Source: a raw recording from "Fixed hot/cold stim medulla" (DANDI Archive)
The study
The authors use two-photon calcium imaging in live larval zebrafish while the water flowing past them is warmed and cooled, to ask how neurons of the medulla represent hot and cold.

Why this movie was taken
It is one of many optical planes recorded one after another, each during its own run of the same temperature sequence; it was not chosen for what it shows. Fish 91, 6 days old, nac -/-, Elavl3-H2B:GCaMP6s; plane index 3, aimed at the medulla, though neighbouring regions may be included. The indicator is in neuronal nuclei: each small spot is a nucleus, brighter when its neuron is active. One grey panel, 0-1068 s, 171 frames, each a 6.3 s average of 15 raw frames, so faster events are blurred. Pixels 0.893 µm. Light smoothing, fixed contrast, no motion or bleaching correction; the plane can drift and the picture may be rotated or mirrored. Approximate temperatures (°C): 24.7 at start; cools to 19.9 (30-80 s); warms in steps to 24.2 (109 s), 28.9 (167 s), 32.0 (225 s); cools from 312 s to 20.2 (414 s), 18.5 by 500 s; warms to 24.2 (551 s), 30.4 (667 s); cools from 738 s to 26.0 (812 s), 19.6 (927 s); warms to 26.7 (972-1015 s); 25.3 at 1054 s; 27.1 at end.

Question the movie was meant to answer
Does the brightness of any nuclei change with water temperature, and if so, which, where and when?

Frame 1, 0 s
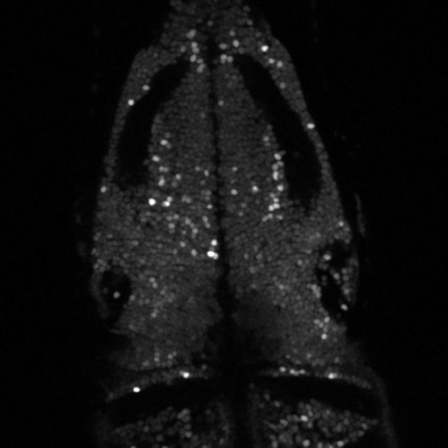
This is probably the hindbrain of a live larval zebrafish, with the medulla tapering toward the spinal cord at the narrow end and cerebellum and possibly midbrain at the broad end. Nearly all neurons should carry the nuclear calcium sensor, so tightly packed cell bodies show as spots. The long, nucleus-free strips flanking the medulla are probably neuropil, where axons and dendrites meet.

In larval zebrafish, thermosensory neurons, including trigeminal ones, carry temperature signals into the hindbrain, whose circuits help adjust swimming. Other work describes neurons that rise or fall with heating, some following the level and others its change. When a neuron fires, calcium enters the cell and reaches the nucleus. The nuclear sensor reports this slowly, so sustained activity should show better than brief bursts. The experiment asks which neurons follow warming, cooling or both.

At 24.7 °C, before the first cooling, most nuclei are uniformly dim, consistent with low calcium. A sparse minority is bright: groups beside both neuropil strips, scattered medial cells that are more numerous on one side, and a tight midline cluster on that same side. These neurons may be spontaneously active, tuned to this temperature, or simply rich in sensor; one frame cannot distinguish these.

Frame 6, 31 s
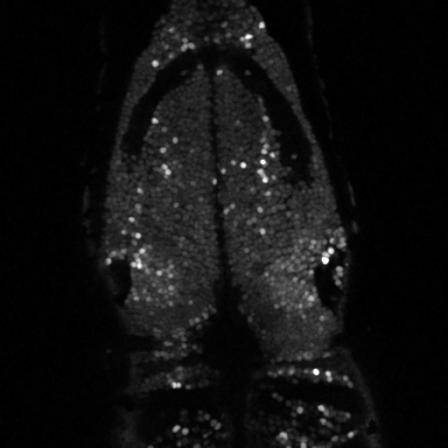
Many medullary neurons become active together before the water cools, so this burst is probably tied to arousal, a swim attempt or spontaneous activity rather than cold. Nuclei on both sides, mostly in the band between the neuropil strips and the broad end, brighten by 6 s and peak around 13 s. By 25 s that band is mostly dim. Such a widespread, bilateral rise suggests shared drive to much of the local network.

Groups beside the lateral cell-poor pockets brighten on both sides by 25 s, more clearly by 31 s. This rise starts just before the nominal cooling onset, so a cold response is possible but unproven; persistence through the cold step and repetition at later coolings would support one.

The imaging depth also shifted: the neuropil strips now join across the midline, so other nuclei are being sampled. The earlier midline cluster's disappearance therefore need not mean those neurons fell silent, but the bright cells beside the neuropil still form stable groups from 19 s.

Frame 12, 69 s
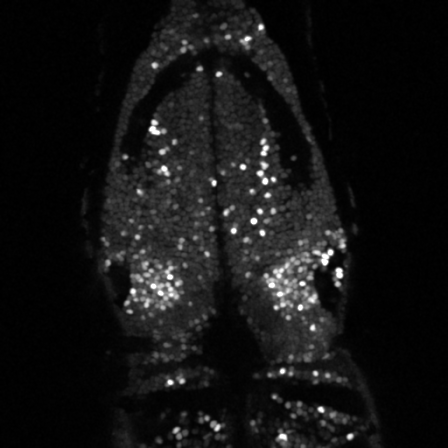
Two mirror-image populations just medial to the lateral cell-poor pockets are recruited steadily as the water cools, making them this plane's strongest cold-response candidates. Their diffuse early rise becomes dozens of distinct bright nuclei by 57 s and intensifies through 69 s, to about two and a half times their later resting brightness. The outlines and neuropil hardly move, so calcium entry explains this better than a depth shift. Neurons probably join at different temperatures or delays, although slow nuclear calcium build-up could also stretch the response; falling temperature and sustained cold are not yet separable.

Not all active cells belong to this response: several on one pocket's rim, bright at 31 s, fade as the main group rises, while rim cells of the other pocket stay intense. Neurons beside the neuropil and near the midline also switch on, some only at 63-69 s, while most of the packed tissue stays dim.

Hindbrain remains the best reading of the region: the arching neuropil lies toward the cord-like narrow end, and the median gap that opens toward the broad end fits the fourth ventricle in front of the cerebellum. The pockets are not identified. Warming should reveal whether the paired activity reverses.

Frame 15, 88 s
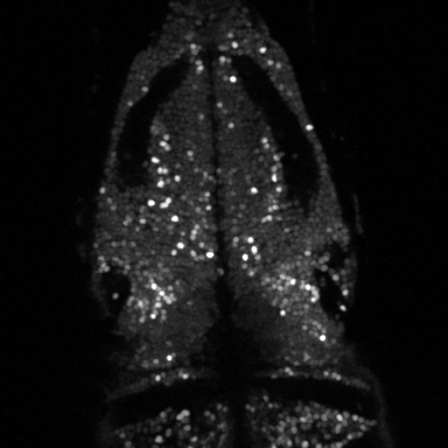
The paired cold-response candidates beside the lateral pockets lose much of their activity as cooling gives way to warming, consistent with withdrawal of cold drive. They remain intense at 75 s, dim slightly by 82 s, and by 88 s only scattered nuclei stay bright. However, the plane shifts during the same seconds: the neuropil strips separate at the midline and more nuclei enter view at the broad end. Some of the dimming could therefore come from sampling different cells, and the reversal is only provisional. Slow calcium clearance would also delay any true decline.

A separate set of neurons near the midline, level with and just toward the narrow end from these populations, switches on by 75 s on both sides. That rise precedes both warming and the shift, so it reflects real activity, perhaps a delayed response to cold or swim-related firing. Bright cells persist there at 88 s while the pocket groups fade, suggesting different dynamics, although individual identities are uncertain across the shift.

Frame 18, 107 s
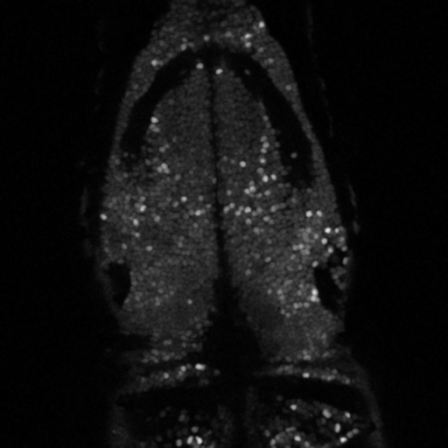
The paired cold-response candidates beside the lateral pockets really do fall quiet as the water warms toward 24 °C, as expected if cold drive is being withdrawn. Both groups dim from 88 to 94 s while the anatomy barely moves. By 107 s the neuropil again joins across the midline, as it did at the height of the cold response, yet one pocket's group is nearly dark and the other keeps only a few bright nuclei. This strengthens the provisional reversal at 88 s, although the depth match is approximate.

A separate population behaves one-sidedly. At 94 s many neurons between the neuropil and the pocket brighten on one side, while the medial cluster opposite dims. By 107 s that side has faded and more bright cells lie opposite. This could be lateralised, turn-related firing, as hindbrain circuits show in other studies, but the plane shift from 101 s means the apparent side switch may reflect different cells. No warm-activated group is yet convincing.

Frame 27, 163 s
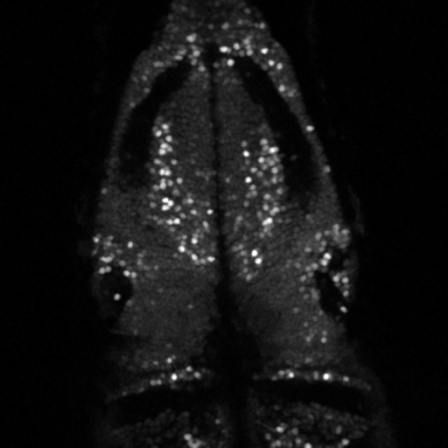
Neurons on both sides of the midline fire together as the water warms beyond 24 °C, the first candidate warm response in this plane. Midline clusters and scattered cells between the neuropil and midline are bright at 144 s, then partly fade by 151 s. The anatomy at 144 s resembles 113-119 s and that at 151 s closely matches 113 s, yet the clusters are brighter in both later views, so calcium probably did rise. The quick fading fits a response to the warming step, but also an arousal- or swim-related burst like the one near 13 s.

The fish then probably struggles: nuclei smear into streaks at 157 s, in the middle of the warming step. By 163 s the mirror-image columns lining the neuropil and many medial neurons are bright on both sides, as shared premotor drive could produce. The same movement separates the neuropil strips and exposes another depth, where cells in the columns were already bright at 0 s, so the size of this rise is uncertain. The different pattern at 126-138 s, including active cells across the narrow end, also coincides with a shift.

One neuron beside the neuropil apparently stays bright from 113 to 151 s, suggesting sustained firing. The paired cold-response groups remain mostly quiet at 144-151 s, consistent with lost cold drive.

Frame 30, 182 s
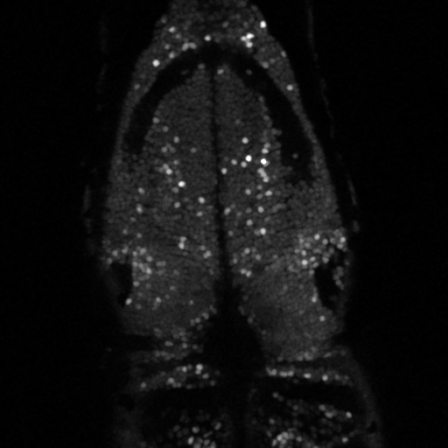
Many neurons in the mirror-image columns beside the neuropil lose activity together from 163 to 176 s, while the anatomy barely moves. Real calcium clearance therefore explains the dimming better than a depth change, and supports the 163 s columns having been at least partly a burst of firing. Because the water is near 28.9 °C rather than cooling, these cells probably do not simply follow warm temperature. They could respond to the warming step or adapt to it, but a swim- or arousal-related burst fits too, since the fish had just moved.

The decline is selective: a few paramedian neurons closer to the pockets stay bright on both sides through 176 s, suggesting sustained firing, and several near the midline brighten then.

At 182 s the neuropil joins across the midline again, so the sparser pattern there reflects another depth. Moderately bright cells flank both pockets, but they lie mostly along the narrow-end border of the earlier cold-response groups, whose dense centres stay dim. They may therefore be neighbours with different tuning rather than cold-response cells firing in warm water.

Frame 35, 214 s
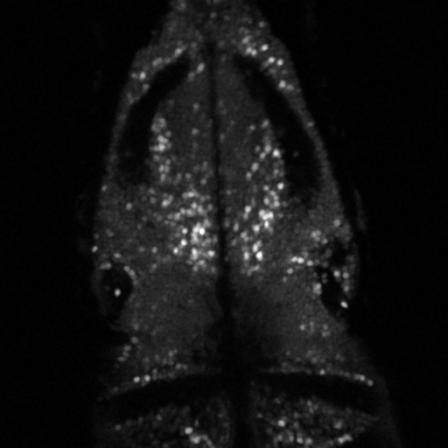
Neurons along the narrow-end border of the pocket groups are active on both sides while the water is well above its starting temperature. They hold moderate to bright activity from 182 to 201 s with the anatomy steady, and one side flares at 188 s, so the signal is real. They sit roughly 20 µm toward the narrow end from the densest cold-response cells. Those stay close to their resting brightness, almost completely on one side and with modest activity on the other. This is therefore mostly a neighbouring warm- or arousal-linked set, with limited overlap, and does not show that the main cold population fires in warmth.

Between the neuropil and midline, neurons follow separate courses: several fade by 201 s, while one beside the midline and one lateral cell opposite brighten. The whole medulla is therefore not simply tracking temperature.

By 214 s, dense populations on both sides of the midline are bright as the water nears 32 °C. The nuclei smear and the tissue shifts depth at 207-214 s, separating the neuropil strips, so different cells are now sampled. The fish probably struggled during the warming step, firing shared premotor networks; a heat response is also possible. Persistence at this depth would favour sustained heat drive.

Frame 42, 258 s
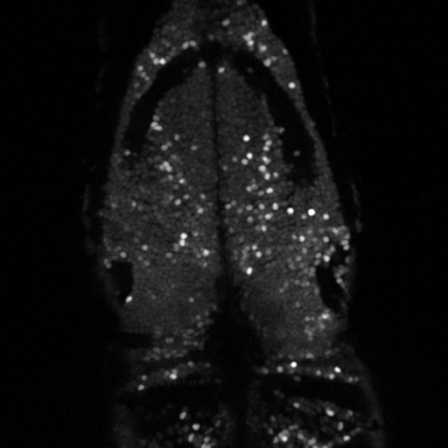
Compact paramedian clusters nearer the pockets keep firing as the water reaches and holds about 32 °C, making them this plane's best candidates so far for sustained heat drive. Many cells stay bright from 226 to 251 s, including a trio beside the midline recognisable from 220 s. That probably outlasts calcium clearance from a single burst, although repeated swim attempts could also maintain it. On one side the clusters dim by 251 s at a similar depth while temperature is nominally steady, suggesting adaptation; the trio holds better.

The trio is not simply a heat detector. Bright nuclei occupied the same three positions at 88-94 s, at the end of the first cold step, and two of them at 170 s near 29 °C, whereas they were dark at 0 and 6 s near 24.7 °C. If these are the same cells, they probably respond to departures in either direction.

The columns beside the neuropil are bright too, but one side loses about a quarter of its mean signal between 226 and 239 s in steady heat, so a burst after movement fits at least part of their activity. Near the pockets, the bright cells at 220-226 s lie along the narrow-end border; the main cold-response groups stay dark, as expected for cold drive.

By 258 s the neuropil joins across the midline, so the sparser activity there, and two intense lateral cells, partly reflect another depth.

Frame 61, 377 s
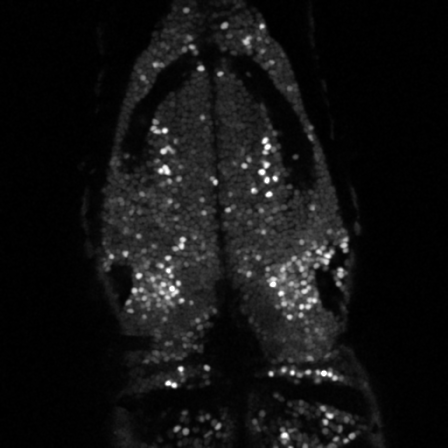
The paired populations medial to the lateral pockets switch on again as the water cools, the repeat needed to make a cooling response convincing. They are quiet at 339 s, diffusely brighter on both sides by 358 s and intense by 377 s, about twice their resting brightness. The neuropil and pockets keep nearly the same outline, so a depth shift is an unlikely cause.

By interpolation the rise starts near 26-27 °C, and at 377 s the water is still near 24-25 °C, about where these groups were quiet at 0 s and fading at 107 s. They therefore probably respond to falling temperature, or adapt to recent warmth, rather than signalling absolute cold alone.

Before this, the fish probably struggles: a paramedian cluster flares on one side at 295 s, nuclei smear at 314 s just as cooling begins, and by 320 s many neurons on both sides of the midline are bright, much as after the movement at 157 s. That burst fades as the plane shifts.

Many neurons between the neuropil and pockets then dim from 339 to 377 s, consistent with lost heat drive or recovery from the struggle. Cells beside the neuropil are as bright or brighter at 377 s, so these columns do not report heat level. A row toward the broad end also brightens at 377 s, strongest on one side.

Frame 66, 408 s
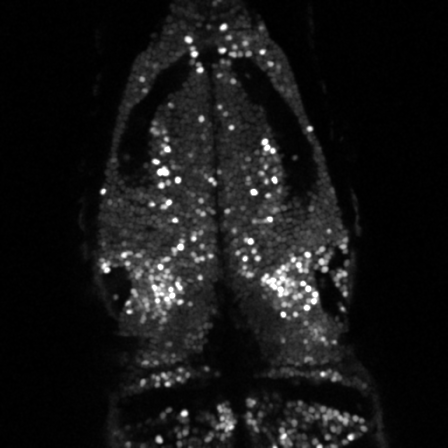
The populations medial to the lateral pockets stay strongly active on both sides as the water cools toward about 20.5 °C, and the medial edge of one group intensifies through 408 s. This second sustained response strengthens the link to cooling. Because temperature is still falling, it cannot yet separate rate from level; the slower cooling after 414 s should help.

A second set, near the midline and just toward the narrow end from the pocket groups, joins later. A few faint cells at 377 s grow brighter on both sides from about 390 s. Paramedian neurons also switched on late in the first cooling, so these may need colder water or longer exposure, although nuclear calcium build-up could add delay.

Neurons lining the neuropil diverge, some fading beside others that brighten, so they are not one temperature-tuned class. The row toward the broad end dims on one side, but changing cell patterns there suggest slow depth drift, making that loss uncertain.

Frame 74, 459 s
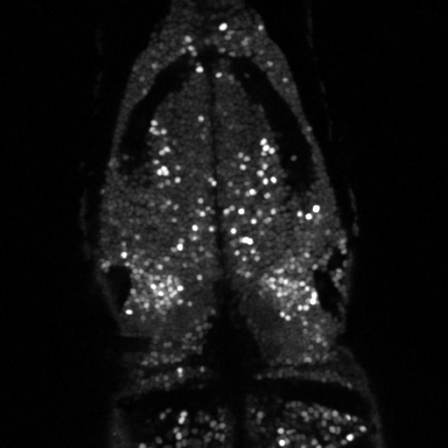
The populations medial to the lateral pockets keep firing on both sides even though cooling slows sharply after 414 s, so they do not simply signal how fast the water cools. They peak near three times resting brightness at 408-414 s, when rapid cooling ends, then soften while the anatomy stays steady, suggesting partial adaptation or loss of a rate-driven component. At 459 s they still stand above twice resting, longer than their fading during the first warming would lead us to expect from leftover calcium alone. They probably combine a response to cooling with sustained cold drive, or adapt slowly.

The late paramedian set is near its peak at 414-427 s, especially on one side, and mostly holds through 440 s, as expected for neurons needing colder water or longer exposure. On that side it includes the positions of the midline trio that fired near 32 °C, now bright near 20 °C. Some of these neurons may therefore respond at both thermal extremes, although depth differences leave single-cell identity probable rather than certain. By 452 s the plane has shifted, making later losses there and along the broad-end row uncertain.

At the new depth, three lateral neurons between neuropil and pocket flare on one side by 459 s, perhaps turn-related or spontaneous firing.

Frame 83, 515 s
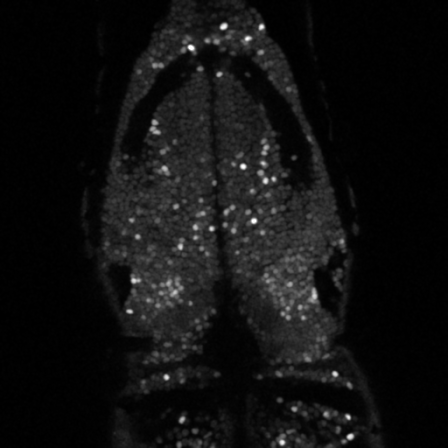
The populations medial to the lateral pockets lose drive on both sides as warming begins. They fire through slow cooling until 503 s, with gradual, uneven dimming, then fall sharply by 515 s. The anatomy barely moves after 490 s, and other cells stay bright or brighten, so general dimming or a depth shift is unlikely to explain the drop.

By interpolation the water is still near 20 °C, about where these groups were intense at 408 s. Absolute cold alone therefore cannot explain their activity: probably they combine slowly adapting cold drive with suppression or withdrawal of drive when temperature turns upward.

Several neurons straddling the midline fade over the same seconds, having stayed bright from 490 to 503 s, but a lateral neighbour holds, so its drive differs. The lateral trio seen at 459 s and a one-sided burst beside the neuropil at 477 s are largely over by 490 s, a poor match to steady cold, although a slight depth change then may contribute. Scattered cells at the narrow end and in the broad-end row brighten by 515 s, possible warming-onset responses.

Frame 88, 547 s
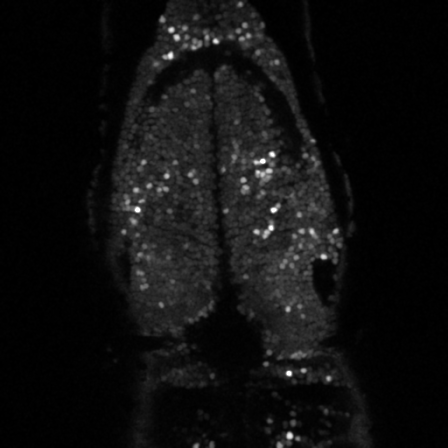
The populations medial to the lateral pockets shut down on both sides as warming continues, repeating their silencing in the first warming. They dim further by 521 s and are nearly quiet by 528 s with the anatomy almost unchanged, so lost drive explains this better than depth. By interpolation the water is then only about 21-22 °C, colder than when they fired strongly during cooling at 377 s, so the direction or recent history of temperature matters as well as its level. The late paramedian set also fades on one side of the midline, while several cells opposite hold.

On that opposite side, neurons between neuropil and midline brighten at 528-534 s and are intense at 540 s. The plane shifts between 534 and 540 s, probably exaggerating the rise, but many dim by 547 s at a matching depth, so part is a real transient. It could be a one-sided warming-onset response or turn-related firing; continued warming favours neither. Brighter cells at the narrow end from 540 s mostly coincide with the shift and remain unproven.

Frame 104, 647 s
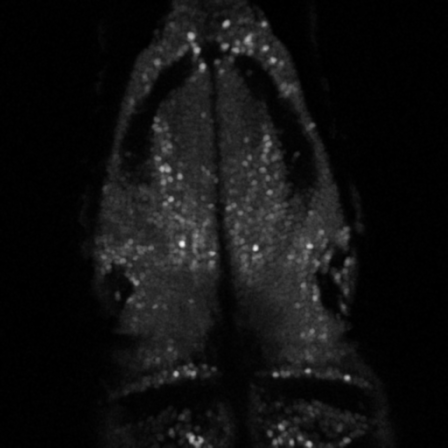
Most recruited neurons stay quiet while the water holds near 24-25 °C, a useful view of the plane's resting state after warming. The paired pocket groups remain close to resting brightness. From 597 to 616 s some cells around them brighten, with a brief flare beside one pocket, mainly along its narrow-end border. This happens during a nearly steady temperature and a slow depth drift, so it is probably spontaneous or newly sampled activity rather than a warm response.

Two neurons bordering the midline on one side are faint or absent at 565-578 s, appear by 597 s and are bright at 616-628 s. The recorded warming begins only near 631 s, so they are not warm-driven; changing depth or spontaneous firing explains them better. The one-sided group between neuropil and midline falls away, its broad-end cells by 565 s and most others by 597 s, as expected for a transient rather than a response to temperature level. A lateral neuron opposite and narrow-end cells stay bright to 628 s, independent of these changes.

Soon after warming starts, many neurons between neuropil and midline light up on both sides at 641 s, brighter than in similar views. Nuclei then smear at 647 s and the plane jumps, so the fish probably begins to struggle during this warming step. Arousal, swim drive or a warming response could each recruit these cells.

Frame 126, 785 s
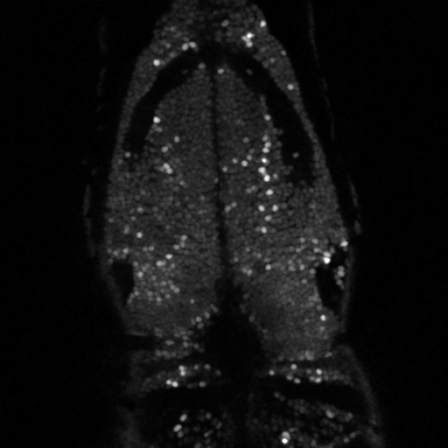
Compact paramedian clusters fire on both sides through the warmest part of the second heating, making sustained heat drive more convincing. After the smear at 647 s many medial neurons flare by 653-660 s, much as at 214 s. The compact clusters outlast that burst and stay strong from 672 to 741 s in closely matching views. The bright cells form nearly the same pattern as at 226-245 s, so largely the same neurons answer both heatings, whereas much of it was dark at a roughly similar depth at 0 s.

These are not purely heat cells: the trio beside the midline, bright again here, also had bright nuclei at the same positions near 20 °C. Columns beside the neuropil stay active but were already bright at 0 s, so they add little evidence for heat drive.

Neurons on one pocket's rim behave differently, strengthening by 716 s and fading by 741 s with the anatomy steady, so they do not simply follow heat.

After cooling begins, the clusters dim on one side by 754 s in still-matching views, while most of the trio holds. By 785 s the plane has shifted and the neuropil rejoins across the midline, so lost heat drive is plausible but only partly shown. At 785 s many moderately active neurons lie medial to one pocket, perhaps the start of a third cooling response; continued brightening on both sides would support that.

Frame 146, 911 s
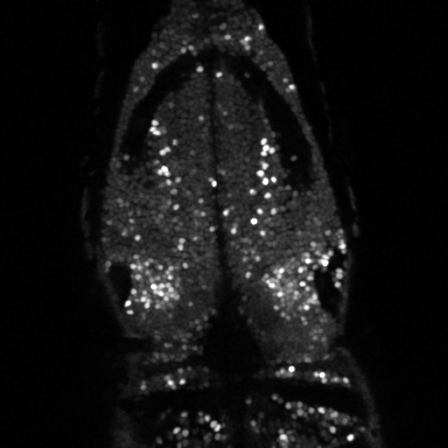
The populations medial to the lateral pockets respond to a third cooling, on both sides, confirming them as this plane's most repeatable temperature-linked neurons. They reach only about 1.4 times resting brightness during the first part of this cooling, by 797-816 s, and hold at or below that through about 870 s while the water drifts slowly from 26 to 24.5 °C. A depth change may contribute to the dip at 829-848 s. The later rise is real at two matched depths: 785 to 892 s and 848 to 911 s.

Recruitment resumes when rapid cooling restarts near 872 s, already at 23-24.5 °C, and exceeds twice resting by 911 s. At about 24.4 °C these groups were much brighter during the rapid second cooling, roughly 2.1 against 1.4 times resting. Cooling rate and recent history therefore probably shape the response as well as cold itself. Adaptation or different sampled cells could contribute.

Scattered paramedian neurons join by 911 s, again late and near 21 °C, fitting a colder threshold or longer exposure. The midline trio's positions were dark at 817-842 s near 25-26 °C, so its neurons are quiet at intermediate temperature.

Columns beside the neuropil also brighten from 848 to 911 s, and so follow neither heat nor arousal alone. Neurons toward the broad end brighten too, but most packed tissue stays dim.

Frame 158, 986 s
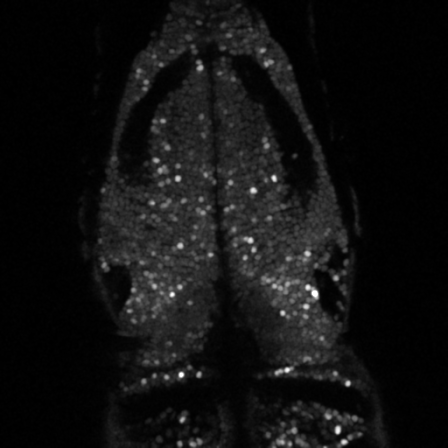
The populations medial to the lateral pockets keep firing on both sides after cooling ends. The water holds near 19 °C from 927 to 972 s, so this is the clearest evidence yet for sustained cold drive. They peak near two and a half times resting brightness around 917 s, soften only modestly through 974 s, and so probably adapt slowly.

The late paramedian set joins again near 20 °C. A compact cluster on one side, including the midline trio's positions, is weak at 911 s and bright by 924-930 s, and several cells opposite strengthen by 949-961 s. Most hold through 974 s, a third cooling in which they follow the pocket groups, fitting a colder threshold or longer exposure. Because the trio's positions were also bright near 31 °C and dark near 25 °C, some of these cells probably signal thermal extremes rather than cold.

Neurons in the columns beside the neuropil instead fade from 936 s in steady cold, so they do not report temperature level.

By 986 s, just after warming begins, all these populations dim sharply. Lost cold drive fits the two earlier warmings, but a simultaneous depth shift dims unrelated cells too, so the size of the drop is uncertain. One neuron on a pocket's rim stays bright.

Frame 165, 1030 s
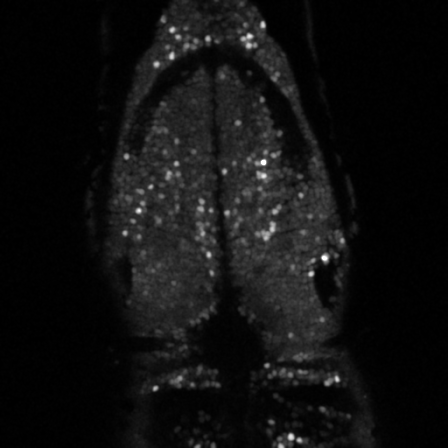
The populations medial to the lateral pockets lose activity on both sides for a third time as warming begins. They fade from 986 to 993 s at a matching depth, marked by the same isolated nucleus in the neuropil, and are almost dark when that view returns at 1018 s. This settles the doubt left at 986 s: the drop was at least partly lost drive, again while the water was probably still cooler than at the start.

Meanwhile the fish probably struggles: nuclei smear at 999 s, and by 1005 s many neurons between neuropil and midline are bright on both sides. The recruitment is real, because columns beside the neuropil and paramedian cells are much brighter at 1018 s than in the matching 993 s view. They dim by 1024 s with temperature near its peak, resembling 163-176 s and favouring swim- or arousal-related firing over heat level, though a warming response remains possible.

At 1030 s the neuropil joins across the midline, so the bright narrow-end and midline cells partly reflect another depth.

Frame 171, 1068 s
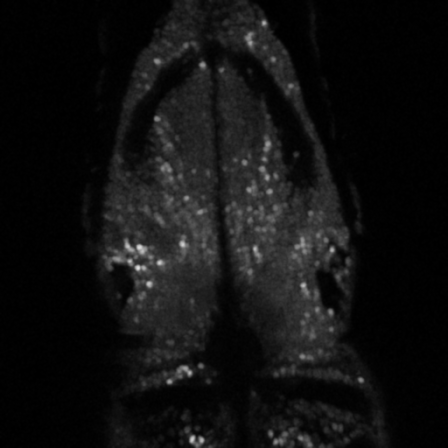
The populations medial to the lateral pockets brighten modestly as the water cools slightly, from about 27 to 25.3 °C. They build from 1037 to 1049 s while the anatomy holds, mainly on one side, so calcium probably did rise. Their brightness at 1049 s, however, is no greater than in matching views at 125-138 s and near 603 s, when the water was nearly steady at 24.5-25 °C. The change could therefore be a return to ordinary activity at that temperature, a weak response to falling temperature, or spontaneous firing. It does not by itself show that cooling drives these cells without cold.

Many midline neurons bright at 1030 s are dim by 1055 s at a similar depth, so part of their activity was a real transient, probably the tail of the struggle-related burst. One lateral neuron stays bright throughout those frames, independent of both changes.

By 1068 s nuclei smear and the tissue shifts as the water warms again, suggesting another struggle. Bright cells around the pockets and beside the neuropil may reflect motor recruitment, rewarming or newly exposed depth; the recording ends before these can be separated.

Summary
Temperature signals from sensory neurons reach the hindbrain, where firing lets calcium into neurons and slowly brightens their nuclear sensor. The narrow end tapers like spinal cord and the broad end fits cerebellum; the lateral pockets are unidentified.

Two mirror-image populations medial to the pockets switch on in all three main coolings: 37-75 s, 358-503 s and 785-974 s, reaching 2.5-3 times resting brightness. In the third they plateau near 1.4 times while the water drifts slowly from 26 to 24.5 °C, then climb once rapid cooling resumes at about 872 s. They persist through held cold and silence soon after each warming onset (82-107, 509-528 and 980-998 s), before the water is warm again. They probably combine falling-temperature drive with slowly adapting cold drive.

Paramedian clusters near the midline fire through both heatings (226-251 and 672-741 s). Other paramedian cells join late in each cooling, and some positions, including a midline trio, are bright at both extremes. Columns beside the neuropil fire in heat, in cold and in bursts, so they do not report temperature level. Most packed neurons stay dim throughout.

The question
Yes for cold, probably for heat. The paired populations are near rest at 0, 163 and 647 s but intense at 408 s, and their rises and falls repeat within steady anatomy (57-69, 339-377, 503-528 and 848-911 s). Activity beside the pockets in warm water (182-226 s) lies mainly in neighbours on their narrow-end border; the main groups stay near rest there. The slight cooling at 1029-1054 s gives no clear extra response.

For heat, the paramedian clusters form nearly the same pattern in two heatings at matched depth, and one side dims as cooling starts (741-754 s). Struggles and depth jumps at 207-214 and 647-653 s obscure their onset. Depth drift, slow nuclear calcium and few repeats still prevent clean tuning curves or a count of responsive neurons.

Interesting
1. The pocket populations depend on thermal history: they are twice resting brightness near 24-25 °C while cooling quickly (377 s), about 1.4 times near 24.4 °C after a slow drift (873 s), and at rest near 21-22 °C while warming (528 s). Rate sensitivity, adaptation or inhibition at warming onset could cause this. Fairly confident; test with ramps of different rates, long holds and inhibitory-cell labelling.

2. Some paramedian neurons may signal thermal extremes. The trio's positions are bright near 31-32 °C (239, 704 s) and 20 °C (88, 427, 930 s), but dark near 25 °C (0, 6, 817, 842 s). Larvae reared at 28.5 °C avoid water above about 30.5 °C and below about 24.5 °C [PMC4294643], so a shared aversion or arousal signal is possible. Moderately confident, because depth shifts limit cell identity; test with volumetric imaging and slow ramps across the whole range.

3. Struggles cluster in warming. Nuclei smear at 157, 207, 314, 647, 999 and 1068 s; all but 314 s fall in warming steps, and bilateral medial bursts follow or accompany them (163, 214, 320, 653 and 1005 s). Warming probably provokes movement, which recruits shared premotor or arousal networks and shifts the plane, so movement can mimic heat responses. Moderately confident, since behaviour was not recorded here; test with tail tracking or motor-nerve recording in a paralysed fish.

